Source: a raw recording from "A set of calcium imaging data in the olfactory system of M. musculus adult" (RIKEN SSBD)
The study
The authors use in vivo two-photon GCaMP imaging of sensory neuron cell bodies, their axon terminals in glomeruli, and mitral/tufted cells, to compare activity during nasal airflow and during odors.

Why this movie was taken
It is one trial of many in a series on mechanosensory (airflow) responses. It shows olfactory sensory neuron cell bodies in the olfactory epithelium (site inferred from the folder name 'OE_odor') under artificial sniffing, one cycle per 0.6 s (inferred), then probably an odor of unknown identity. GCaMP (variant not recorded) brightens when calcium rises. Both panels show the same 509 x 24 µm strip, 0.66 µm per pixel. Top: fluorescence in gray, fixed contrast, lightly smoothed. Bottom: dF/F against the mean of 42-47 s, blurred; black no change, red +18%, yellow +48%, white +90% or more, blue -15%, cyan -30%. The 282 frames are 0.106 s apart, each the mean of 3 scans, from 30.0 to 59.8 s of a 60 s recording. Stimulus times were not recorded; odor onset at about 49 s is only inferred. There is no motion or bleaching correction, and airflow may move the tissue.

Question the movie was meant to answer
Does fluorescence in the cell bodies change during artificial sniffing or around the presumed odor time, and if so where and when?

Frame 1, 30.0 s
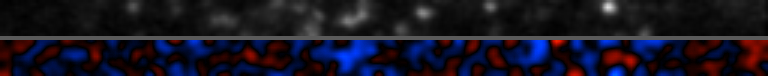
These are the cell bodies of olfactory sensory neurons, packed in the epithelium lining the nasal cavity. Each neuron sends a dendrite with cilia into the mucus and an axon to a glomerulus in the bulb. From other work, most express a single odorant receptor type, which acts through Golf and adenylyl cyclase III to raise cAMP and open CNG channels. Calcium entry and calcium-gated chloride efflux then depolarize the cell, and spiking brings calcium into the soma, where GCaMP reports it. Some of these neurons also respond to mechanical stimuli such as airflow, apparently through the same Golf and cAMP cascade [PMC7198493]. The experiment therefore asks whether sniffed air alone drives these somata, and later what a probable odor adds.

At 30.0 s the neurons show no coordinated activation. About a dozen somata stand out from a dim background, probably because they hold more indicator or resting calcium, or lie better in focus; brightness alone does not mean firing. Relative to the later 42–47 s reference, dF/F is a patchwork of small rises and falls that mostly ignores soma outlines, as expected from photon noise in dim tissue and slight movement. The clearest exception is the curved, probably paired, bright somata near the middle of the strip, about 10% below reference, which could be lower calcium or a slightly different focus. One frame cannot reveal a sniff-locked rhythm, so this serves as a starting state, with airflow possibly already cycling.

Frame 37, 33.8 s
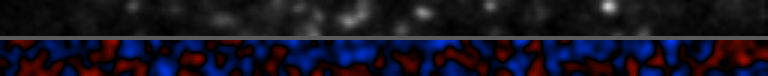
The sensory neurons show no coordinated calcium response over these 3.8 s, but the epithelium is already following a rhythm. Every 0.6 s, the inferred sniff cycle, fluorescence across the strip swings by roughly 1%, and by about 2–5% beside some bright somata. Dim tissue takes part, and the strip does not change as one: the paired central somata dip when the inner flank of the brightest soma and much of the dim tissue rise. Firing would lift each responding cell as a whole, so such opposite swings point mainly to airflow rocking the tissue through the image plane. Any sniff-driven calcium would have to be about this small, and it cannot be separated from the movement here.

Underneath this rhythm the paired central somata stay about 5–9% below the 42–47 s reference, as does the brightest isolated soma, by about 3–7%. Dim tissue differs less, partly because detector offset dilutes its dF/F. Slightly lower calcium is possible, but several unrelated somata offset in the same direction look more like a small difference in focus or position.

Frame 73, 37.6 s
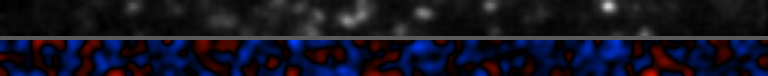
The sensory neurons still show no coordinated calcium response, while the 0.6 s sniff-like movement continues. Somata and dim tissue keep swinging with it by a few percent, some up while others go down. A patch of dim tissue at the far end of the strip that was slightly above reference at 33.8 s falls below it within 0.1 s and returns on later cycles, so it belongs to this rhythm rather than to a neuron firing.

From about 35.7 to 37.0 s, moments near the low phase of the cycle show much of the strip about 2% below the 42–47 s reference, in dim tissue as well as in somata. Averaged over whole cycles the shortfall is only about 1%, and it is shrinking slowly. The paired central somata are still about 4–6% low and the brightest isolated soma about 3–4%. A shared deficit points to a slight difference in focus or tissue position, though weakly lower calcium in many neurons remains possible. If the rhythm is artificial sniffing, airflow is not driving a large, sustained somatic rise here; airflow-sensitive neurons may be few in this strip, or their responses too small to resolve.

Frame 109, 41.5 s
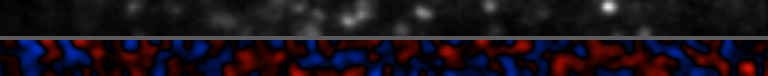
The sensory neurons still show no coordinated calcium response. The strip-wide deficit keeps shrinking, from about 0.7% below the 42–47 s reference to about 0.4% by 41.5 s when averaged over sniff cycles. Larger swings between moments come from the 0.6 s movement, which goes on unchanged. The slow recovery is shared by somata and dim tissue and no cell stands out, so a gradual shift in focus or position, converging on the reference period, explains it more easily than many neurons gaining calcium together.

The paired central somata follow the same slow course, from about 4% below reference to about 2–3% below. They remain somewhat lower than most, but their bright edges make them sensitive to small shifts, so a local calcium difference is not needed.

A small spot in dim tissue at the strip's edge reaches roughly +35% at 40.2 s and is gone within 0.1 s. It has no visible soma beneath it, and that is too brief for a somatic GCaMP transient to decay, so it is noise rather than a neuron firing.

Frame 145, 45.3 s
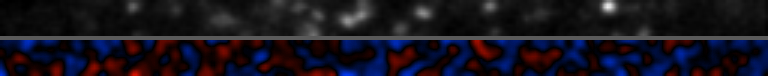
The sensory neurons show no detectable calcium response over these 3.8 s. The same dozen or so somata stay visible at nearly constant brightness. The tissue still moves with the 0.6 s sniff-like cycle, so dim tissue and several somata swing up by about 2–4% while the paired central somata swing down by a similar amount, and no cell steps out of this pattern. From 42 s the frames fall inside the reference window itself, so rises and falls must roughly cancel over it. That balance is not evidence of quiet, but a strong brief transient should still stand out, and none does.

The paired central somata reach the reference level and then waver around it. Much of that wavering follows the movement cycle, which weakens the idea of a local calcium rise there. This serves as a stable pre-odor baseline, though a small sniff-driven calcium signal, steady or rhythmic, would be hidden within it.

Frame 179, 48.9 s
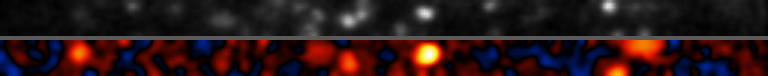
A sparse set of sensory neurons is now switching on, the first cell-specific calcium rise in this trial. The soma beside the paired central cells leads: it departs from baseline at about 48.4–48.5 s, passes +50% by 48.7 s and visibly brightens to more than +80% by 48.9 s. Its dF/F peak lies about 1 µm off its resting centre, so an overlapping neighbour may contribute. Sites at the strip's edges near the brightest isolated soma follow within about 0.3 s; the one at the upper edge is broad and may hold more than one cell. By 48.9 s one member of the central pair and a barely visible cell toward one end have joined them, all at roughly +25–40%. The brightest isolated soma and most others barely change, and these rises far exceed the few-percent movement rhythm, so movement or a focus shift does not explain them.

Onsets spread over less than one sniff cycle in scattered cells suggest a shared stimulus, probably odor reaching neurons whose receptors bind it; cAMP-driven spiking would then raise somatic calcium. The order may reflect receptor affinity or how soon odor reaches each cell. Resting brightness does not predict who responds. Unchanged airflow is an unlikely cause, since the same rhythm was running before without such a rise, but without a stimulus record a change in flow remains possible.

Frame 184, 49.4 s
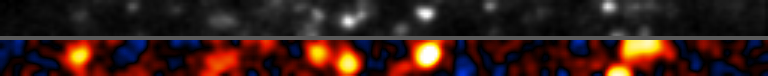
The responding sensory neurons keep gaining calcium, and more join them. Over 0.5 s all the sites from 48.9 s persist and strengthen. The strongest soma passes the +90% display limit, so its later course is hidden on this scale, while the responding member of the central pair climbs from about +27% to +67% and the edge sites from about +30–40% to +60–80%. A dim soma near the pair rises from about +15% to +45% by 49.1 s and holds near +40–50%, and a broader dim soma farther along is starting, at about +20% but still wavering. The brightest isolated soma and several others stay flat, which keeps movement or focus an unlikely cause.

The broad site at the strip's upper edge probably contains at least two neurons, since two dim somata are now visible there.

Calcium builds from one inferred sniff cycle into the next, as expected when spikes continue and both calcium clearance and GCaMP decay are slow. Several cells pause or dip briefly at 49.2–49.3 s. That could be odor arriving in pulses with each sniff, but the tissue movement has the same period, so the two cannot be separated. The staggered strengths probably reflect different receptor affinities for an odor, though a flow change remains unexcluded.

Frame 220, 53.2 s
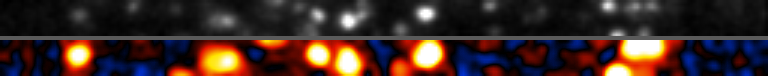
The responding sensory neurons reach their peak, and weaker responders follow. The responding member of the central pair and the dim soma beside the pair reach the +90% display limit by about 50–50.6 s, and the dim cell toward one end is close to it, at about +85%, by 50.6 s. The broad dim soma, only about +20% and wavering at 49.4 s, keeps rising, but unevenly: its stronger part reaches about +75–85% by 52–53 s and its weaker part only about +45%. The two parts differ enough that it is probably two adjacent neurons. Weaker sites at the strip's edge and beside the strongest soma reach about +35–45% near 51 s.

Most cells peak at about 51.5–52.5 s, and some are already falling by 53 s. The soma beside the strongest one drops from about +45% to +30%, and the dim soma by the central pair, judged from its raw brightness because its dF/F is off scale, has lost about a fifth of its rise. In others entry and clearance are probably nearly balanced. The early falls suggest that adaptation, or a waning stimulus, reduces spiking at different rates. The late, slowly rising cells may carry receptors with lower affinity. The brightest isolated soma stays within a few percent of baseline, so selectivity holds, favouring an odor over a general airflow effect.

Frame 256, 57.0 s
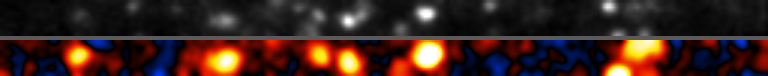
Most responding sensory neurons are now losing calcium, while two hold up longer. On dF/F the dim cell toward one end falls from about +86% at 53.2 s to +60% at 57.0 s, and the dim soma beside the central pair from about +90% to +47%. The two neurons at the upper edge next to the brightest isolated soma stay near the display limit until about 55 s, then drop to about +65–80%, flickering with the sniff-like movement. Raw brightness, which is less limited by the dF/F display, shows how much that limit hides: by 57.0 s the dim soma by the pair keeps under 40% of its peak rise, while the end cell and the edge neurons, including the one at the lower edge that is still off scale, keep about 55–65%. The responding member of the pair also falls clearly. The strongest soma declines too, but only by about 15–20%.

The broad site behaves differently in its two parts, strengthening the two-neuron reading. The stronger part stays at its late plateau, near +80%, while the weaker part eases from about +45% to +35%. Non-responders do not dim, which argues against bleaching or focus drift.

Spiking has probably slowed, so calcium clearance exceeds entry. Adaptation could do this, since calcium feeds back on the CNG channels [PMC9960254], for example through calmodulin, as could odor ending; without stimulus times these cannot be separated.

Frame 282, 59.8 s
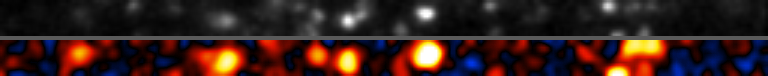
The responding sensory neurons continue to lose calcium at different rates, and most remain well above baseline when the movie ends. The dim cell toward one end falls from about +60% to +40% and the dim soma beside the central pair from about +47% to +35%. The responding pair member eases from about +82% to +70%. The stronger part of the broad site barely declines. The two upper-edge neurons swing between about +60% and +85% every 0.6 s around a falling mean; tissue movement at the strip's edge explains this better than renewed firing. The strongest soma stays off-scale on dF/F, but its unsaturated rim has dimmed to about 70% of its peak rise, and the off-scale lower-edge neuron to about half.

Such gradual, cell-by-cell decline probably reflects reduced spiking plus slow calcium clearance and GCaMP decay, from adaptation or odor ending. Non-responders stay flat while the sniff-like movement continues, so loss of focus is not the cause. Overall, sniffing produced a small 0.6 s fluorescence rhythm, mostly movement, and no clear somatic response before about 48.4 s. A selective, sustained rise in about a dozen sites followed, best explained by odor, though stimulus times are needed to confirm it.

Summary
Olfactory sensory neurons convert odor binding, and in some cells mechanical stimuli such as airflow, into cAMP. From other work, cAMP opens CNG channels, calcium-gated chloride efflux adds depolarization, and spiking raises somatic calcium, which GCaMP reports. Most neurons express one receptor type, so an odor should recruit only a subset.

From 30.0 to about 48.4 s the neurons showed no cell-specific calcium rise. Fluorescence did follow a 0.6 s rhythm, about 1% over most of the strip and 2–6% beside some somata, with neighbouring sites swinging in opposite directions, so it is mostly tissue movement. A slow recovery from a small shared deficit, complete by about 43 s, was probably a focus or position change. At 48.4–48.5 s one soma switched on, and the other early responders followed by 48.9 s. Weaker cells joined over the next second. Most peaked at about 51.5–52.5 s and then lost calcium at different rates, probably as spiking slowed, yet most responders remained elevated at 59.8 s. About a dozen sites responded; a similar number of visible somata stayed flat.

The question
The movie answers this partly. Around the presumed odor time, fluorescence clearly changes: about a dozen sites rise from 48.4–49.5 s, mostly peak near 52 s and are mostly still elevated at 59.8 s. They are scattered along the strip, including one member of the central pair and neighbouring cells, a dim cell toward one end and groups at the strip's edges. Flat non-responders argue against movement, focus or bleaching. Three other trials of the same strip show the same main responders starting within about 0.1 s of the times seen here, so the rise is tied to a repeated, timed stimulus. Odor is the likeliest cause, but a timed flow change remains possible.

For sniffing, fluorescence changes with a 0.6 s period throughout, before and during the odor period. The rhythm keeps the same phase in all four trials, as expected of a timed sniffing device rather than the animal's own breathing. Sites follow one phase or its opposite, in somata and dim tissue alike, which fits movement better than calcium. A real sniff-locked calcium signal of a few percent, or a steady one present throughout, is not excluded.

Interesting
1. Resting brightness does not predict responsiveness. The dim end cell and edge neurons respond strongly, while the brightest isolated soma and one of the central pair stay nearly flat. Receptor identity probably matters more than indicator level or resting calcium. I am fairly sure of the mismatch, which repeats in the other trials, though low baselines inflate dF/F. A panel of odors, plus forskolin to raise cAMP directly, would show whether silent cells are competent.

2. Recruitment is staggered. The strongest soma starts about 0.4 s before most early responders, and the broad site is only near +20% at 49.4 s but reaches about +75–85% in its stronger part by 52–53 s. This order repeats across trials. It could reflect receptor affinity, slower odor access through mucus, or smaller signals crossing noise late. Concentration series with recorded onset should shorten affinity-related delays.

3. Decline differs between cells. By 59.5 s the dim soma beside the central pair keeps about a quarter of its peak rise, the end and edge cells about 40–50%, the strongest soma about 70%, and the stronger part of the broad site nearly all. This pattern also repeats across trials, so it probably belongs to the cells, through different adaptation, calcium clearance or indicator saturation. Varying odor duration and imaging through full recovery, with an unsaturated display, would help separate these.

